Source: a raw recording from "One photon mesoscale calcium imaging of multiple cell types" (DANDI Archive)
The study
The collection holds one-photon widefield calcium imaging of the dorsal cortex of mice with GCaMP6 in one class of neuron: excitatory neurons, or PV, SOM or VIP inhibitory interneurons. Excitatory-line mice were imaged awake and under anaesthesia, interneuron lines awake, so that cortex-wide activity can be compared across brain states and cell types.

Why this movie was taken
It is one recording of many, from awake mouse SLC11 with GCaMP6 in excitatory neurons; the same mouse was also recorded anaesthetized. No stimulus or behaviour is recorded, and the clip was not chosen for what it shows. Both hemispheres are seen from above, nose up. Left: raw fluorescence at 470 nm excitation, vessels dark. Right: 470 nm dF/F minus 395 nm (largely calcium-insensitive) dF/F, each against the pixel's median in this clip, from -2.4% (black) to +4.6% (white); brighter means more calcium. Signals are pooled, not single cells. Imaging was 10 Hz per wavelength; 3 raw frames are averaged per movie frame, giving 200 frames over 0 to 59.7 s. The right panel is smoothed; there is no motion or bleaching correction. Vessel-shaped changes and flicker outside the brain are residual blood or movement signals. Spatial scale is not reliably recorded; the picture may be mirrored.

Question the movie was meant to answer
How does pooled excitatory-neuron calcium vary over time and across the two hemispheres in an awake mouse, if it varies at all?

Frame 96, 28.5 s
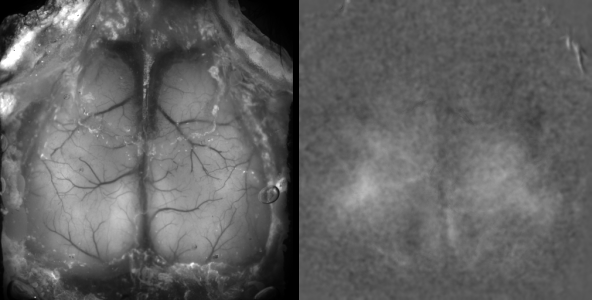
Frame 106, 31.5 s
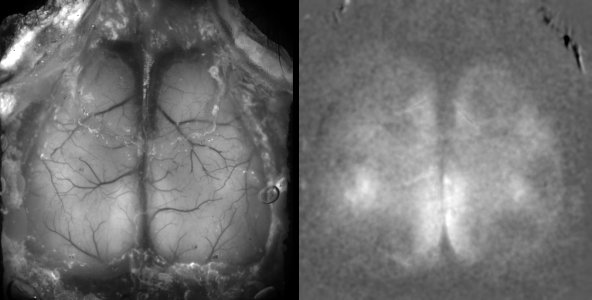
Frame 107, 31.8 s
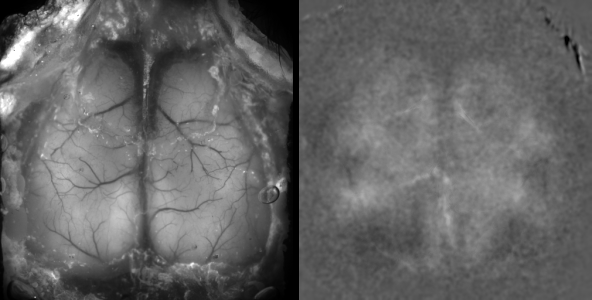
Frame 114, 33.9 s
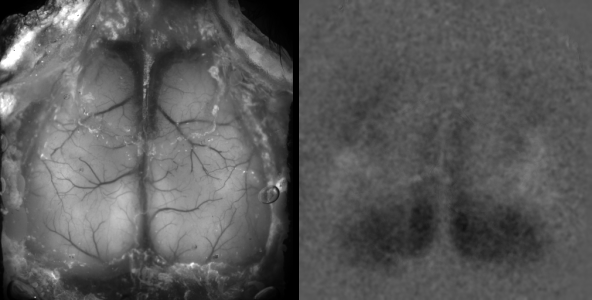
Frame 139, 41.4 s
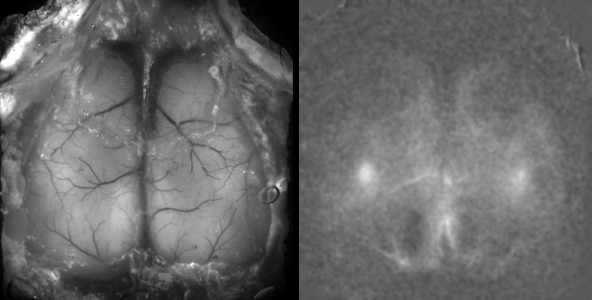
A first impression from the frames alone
Retrosplenial neurons flip between low and raised calcium on successive frames, in phase across hemispheres. My notes record about 1% below median at 34.5 and 35.1 s and about 1% above at 34.8 and 35.4 s. The uncorrected fluorescence alternates too, while the calcium-insensitive reference stays smooth, so blood is an unlikely cause. The sharp drop at 31.8 s and the reversals at 33.0-33.9 s suggest the episode began earlier, straight after the large retrosplenial burst. Strict alternation at the frame limit may be an aliased or blurred faster rhythm. Inference: a local retrosplenial or anterior thalamic oscillation released after a strong burst, confined to the midline while visual and lateral cortex stay out of it. The background predicts nothing like this. Only about five frames show it clearly, so chance is not excluded.

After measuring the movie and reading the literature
One brief fast calcium flicker in retrosplenial cortex
Once, for about two seconds, pooled nerve-cell calcium in a midline brain area of one awake mouse rose and fell together on both sides about every 0.6 seconds; this area often fluctuates fast, but no other recording examined showed such a regular run.

The tests that would settle this could not be run: the 10 Hz frames of both wavelengths, behaviour and a field-potential electrode are not available. The replication test could be run and came out against a recurring rhythm: 0 of 5 other movies has a comparable retrosplenial (RSC) run.

What is seen is real. Between 33.6 and 35.7 s, RSC on both sides reversed seven times in a row by at least 1%. Uncorrected 470 nm fluorescence alternates, the reconstructed 395 nm reference does not, the background is flat and no shift was found. The map is two mirror-image RSC bands. Blood, lamp flicker and movement are therefore unlikely.

Processing could shape it. Averaging three frames puts 1.67 Hz at the limit, so rhythms of about 1.5-1.8 Hz look like strict alternation and 5 Hz could alias into it, at a third of its size. Averaging cannot create a change confined to RSC. The clip was not chosen for this, but the episode was picked by eye.

Chance is less likely but not excluded. Single-test p is about 0.0025; corrected for six movies 0.015, and for four regions as well 0.06. The uncorrected trace alone is weak (p=0.12 and 0.033).

The first reader's interpretation is mostly not borne out. Release by a strong burst fails: 1 of 5 large bursts in this movie and 1 of 20 across the six movies was followed by such a run. The thalamus is untested. Visual cortex does follow at a third of the amplitude, but no more than its usual relation to RSC, and the signal fades smoothly sideways, so confinement to RSC is compatible with scatter. "The background predicts nothing like this" is too strong: RSC is the most variable of four regions from frame to frame in 5 of 5 excitatory-line movies, with a vessel caveat in one, and not in the one VIP movie. The episode's map recurs elsewhere in this movie, though rarely as large: 1.6% of other frames.

The best reading is a strong, regular-looking stretch of existing fast RSC activity. Whether there was a true oscillator is undecided on three to four cycles.

The nearest opened paper is PMC12894671, with brief 5 Hz V1-RSC bouts in awake mice by voltage imaging; PMC8686110 describes a ketamine-linked 1-3 Hz RSC rhythm. What is left as new is one short awake calcium episode at an apparent 1.5-1.8 Hz in one mouse. The source article was not found.

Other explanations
Not exclusive of one another. (a) Chance alternation of irregular fluctuation: 0.35. For: broad spectrum near 1 Hz, no 1.67 Hz peak over the whole clip; corrected p up to 0.06. Against: single-test p 0.0025. (b) A distinct delta-range RSC bout: 0.15. For: surrogates, RSC focus; in the 28-40 s window power is broad over 0.94-1.56 Hz. Against: no repeat, 3-4 cycles. (c) Release by the preceding burst: 0.05. Against: 1 of 5 large RSC bursts here, and 1 of 20 assessable across the six movies, was followed within 4.5 s by a run of >=5. (d) Aliased 5 Hz bout: 0.07. 5 Hz also alternates after 3-frame averaging, but keeps a third of its amplitude; +-2% injected gave a long run in 10% of trials. (e) Blood, flicker, pairing, movement: 0.03. Smooth 395 nm, flat background, S1/M2 unaffected, no shift. (f) Ripple- or movement-linked RSC suppression: 0.15, untestable here; S1 weakly opposite, r -0.34.

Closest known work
Nearest opened: PMC12894671 (passages), spontaneous and evoked 5 Hz bouts in V1 with similar RSC bouts in awake mice, widefield voltage. Same: brief awake bouts including RSC. Differs: 5 Hz, V1-led, voltage. PMC8686110 (passages), a commentary describing Vesuna et al. 2020 (original not read): 1-3 Hz posteromedial/RSC rhythm after ketamine. Same area and band; differs: drug-induced. PMC11116703 (passages): bilateral RSC components in widefield calcium most prominent in deep anaesthesia, least awake; cites the 1-3 Hz rhythm. PMC9876570 (passages): awake ripples with strongest deactivation in agranular RSC; could give single dips. PMC5648115 (passages): 0.4-4 Hz GCaMP6 connectivity awake and under ketamine/xylazine, averaged. PMC7096182: abstract only, not opened. Left as new: one short undrugged awake calcium episode centred on RSC at apparent 1.5-1.8 Hz.

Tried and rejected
Burst release: 1 of 20. Independent V1 participation: the V1-on-RSC slope is no larger in the episode (0.33) than outside (0.39), and amplitude falls smoothly from 0.94 to 0.13 with lateral distance, so spread or scatter from RSC suffices. Movement, flicker, pairing. SLC12 fr189-197 as a replicate: mixed with cortex-wide events. First V1 positive control at +-1% missed; repeated as a sweep. In that movie V1 alone gives p 0.08-0.19, S1/M2 0.07-0.5 by phase surrogates. Reconstructed RSC 395 nm also gave low phase-surrogate p (0.0005), but at fr174-181, smaller (0.34), and not by IAAFT (0.40).

